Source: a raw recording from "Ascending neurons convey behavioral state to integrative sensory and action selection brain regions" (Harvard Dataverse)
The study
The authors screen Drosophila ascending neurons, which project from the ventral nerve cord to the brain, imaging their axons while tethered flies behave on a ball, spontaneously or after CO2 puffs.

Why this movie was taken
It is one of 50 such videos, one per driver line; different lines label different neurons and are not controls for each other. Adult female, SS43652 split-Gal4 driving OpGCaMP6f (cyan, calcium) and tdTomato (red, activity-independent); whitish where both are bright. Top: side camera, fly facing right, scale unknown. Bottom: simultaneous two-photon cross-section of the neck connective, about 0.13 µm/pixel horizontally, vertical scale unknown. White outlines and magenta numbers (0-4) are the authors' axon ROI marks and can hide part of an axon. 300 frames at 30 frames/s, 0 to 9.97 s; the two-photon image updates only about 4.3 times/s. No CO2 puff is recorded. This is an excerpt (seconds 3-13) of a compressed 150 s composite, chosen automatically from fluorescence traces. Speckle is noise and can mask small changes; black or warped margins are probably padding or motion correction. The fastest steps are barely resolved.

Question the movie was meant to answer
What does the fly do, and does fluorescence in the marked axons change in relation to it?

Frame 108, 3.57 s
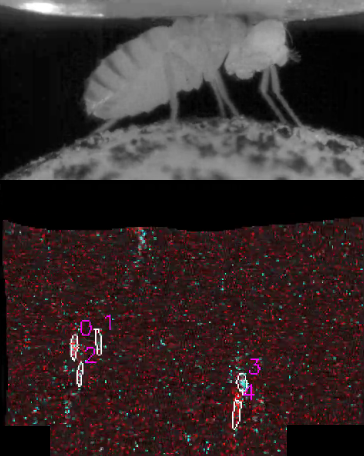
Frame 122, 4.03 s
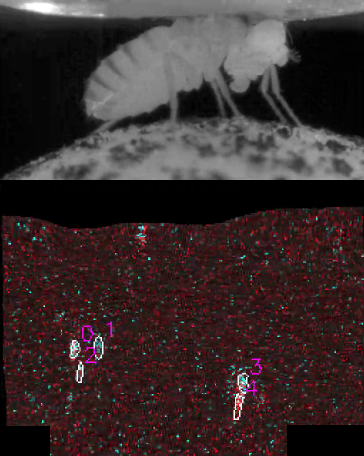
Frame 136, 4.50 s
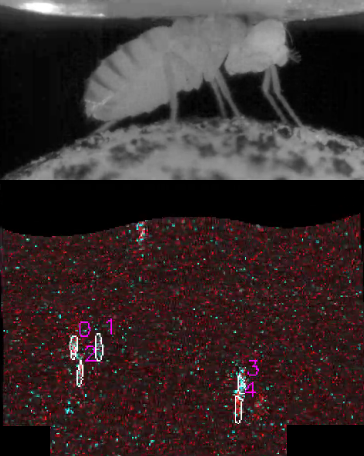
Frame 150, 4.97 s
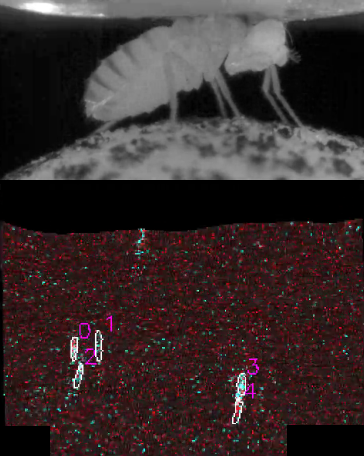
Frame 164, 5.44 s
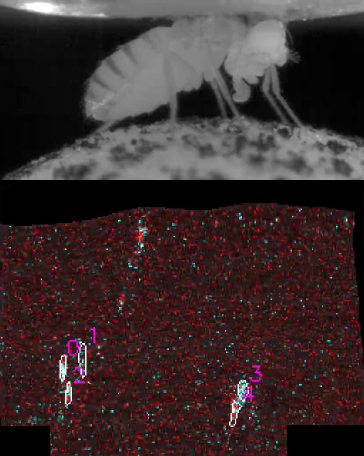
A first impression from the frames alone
Calcium stays raised in both sides' axons for about 5 s across four proboscis cycles instead of following each extension. Seen: axon 3 gains OpGCaMP6f by about 3.4 s and axon 0 clearly by about 4.0 s. Both stay above their leg-moving level, with brief dips, through extensions and the gaps between them, then fall when the legs move again. Inference: the axons may report a lasting state (quiet bracing, readiness to feed, or a running integral of proboscis movements) rather than a copy of each motor command. An indicator that decays within a second or so could smooth the cycles, but the signal does not sag clearly over gaps of about 1 s. One bout cannot separate rest, lowered abdomen and proboscis activity.

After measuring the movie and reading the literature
Neck axons stay raised during one still bout
In one still bout of one fly, calcium in four of five marked neck regions stayed raised through four proboscis extensions and the pauses between them, then fell when the legs moved again.

The tests that would decide the cause could not be run: this excerpt has one still bout, no rest bout without extensions and no lone extension, and no other movie shows this line.

What is seen: the legs are still from about 2.65 to 8.3 s, with four proboscis extensions starting near 3.5, 5.1, 6.6 and 8.2 s. Four of five ROIs are greener during the extensions and gaps than while the legs move (p from 2.8e-7 to 5.4e-5), and in none of the four do extensions differ from gaps. The fifth, axon 1, is flat. The first reader's central observation holds, and extends to axons 2 and 4. ROIs may not be separate neurons.

What it means is less certain. For axons 0 and 3 together, rest with a 0.6 s decay explains 83% of variance, extensions alone at most 45%, and the best-fitting step starts at 2.3-2.7 s, before the first extension. A step starting at the first extension fits worse by about 14-21 AIC units. A long running count fits poorly. I favour a resting-state signal, at 0.62.

Several measurements go the other way. The early rise reaches significance in two of four ROIs, from four samples; it is clearly a green rise only in axon 0, and in axon 3 it is mostly lower red. Axon 3 then drops back at 3.6-3.8 s. The level before the first extension is below that of later gaps (p=0.014). With a 1 s decay, close to the paper's value, adding extensions or their count improves the fit by 3-7 units. The last extension ends as leg movement resumes, so the fall is ambiguous. Posture also changes with rest.

Could processing make it? The excerpt was chosen automatically from fluorescence traces, so a clear change was favoured and its coincidence with rest should be discounted. The image is a compressed, motion-corrected rendering with redrawn outlines, not dF/F. Steady red over the plateau and flat axon 1 argue against an artefact for the plateau, less so for the early rise.

Other lines show the rise is not generic: 0 of 4 movies have it, and SS42740 is opposite.

The source paper (PMC10076225, opened) already describes rest ANs in SS27485 and extension-integrating PE-ANs in SS31232, and notes extensions during rest. SS43652 is not named in its text but should be plotted in Fig. 2d. What is left is a single, undescribed example of a known kind.

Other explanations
(1) Rest plus a lasting added contribution from extensions: 0.18. For: lower level before the first extension; axon 0 steps from -30 to -2 near 3.6 s; rest+count slightly better at 0.3 s decay (AIC 160 versus 167) and at 1 s (169 versus 176). Against: no gain at 0.6 s decay, and no climb from gap to gap.

(2) A proboscis-bout state starting at the first extension: 0.06. For: R2=0.77, and axon 3's clear green rise comes later. Against: about 14-21 AIC units worse.

(3) Abdomen or body posture: 0.05. It settles over 2.5-4 s and lifts from about 8.5 s; not separable here.

(4) Running extension count, as in PE-ANs: 0.03. Windows of 5-10 s give R2 0.07 and 0.03, and the signal falls when a long count would be highest.

(5) Copy of each extension smoothed by the indicator: 0.01. A 1 s decay should still swing by about 0.98 of the mean; no such swing was seen.

(6) Motion, focus, ROI marks, rendering: 0.05. Against: steady red over the plateau, flat axon 1. For: red falls in axons 3 and 4 just before the first extension, and masks are imperfect.

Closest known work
PMC10076225 (opened), rest ANs of SS27485. Same: axons predicted by resting epochs. Differs: another line. Left as new: one example in SS43652 of a plateau not modulated by four extensions, probably already plotted, though not described.

Same paper, PE-ANs of SS31232. Same behaviour. Differs: slow ramp over trains, plateau by the seventh extension; here no climb across gaps, but only four extensions.

PMC11446846 (opened at keyword passages): BRK ascending neurons drive halting and are required in grooming. Same: ascending neurons tied to not walking. Differs: grooming-linked; here calcium is low during leg movement.

PMC10168698 (abstract only, not opened): serotonergic brain neurons inhibited during walk; similar sign, different cells.

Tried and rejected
Automatic filled outlines: bright pixels merge with white lines, so whole-ROI G-R was used. Those masks still have errors at 5.23 s and at the 3/4 boundary. Brightness in rings outside the ROIs was uninformative. Whole-frame colour counts in other movies showed nothing useful. Searches returned nothing naming SS43652 in the titles and openings shown. Not run: full 150 s traces, rest without extensions, lone extensions, fixed proboscis (data not available here).

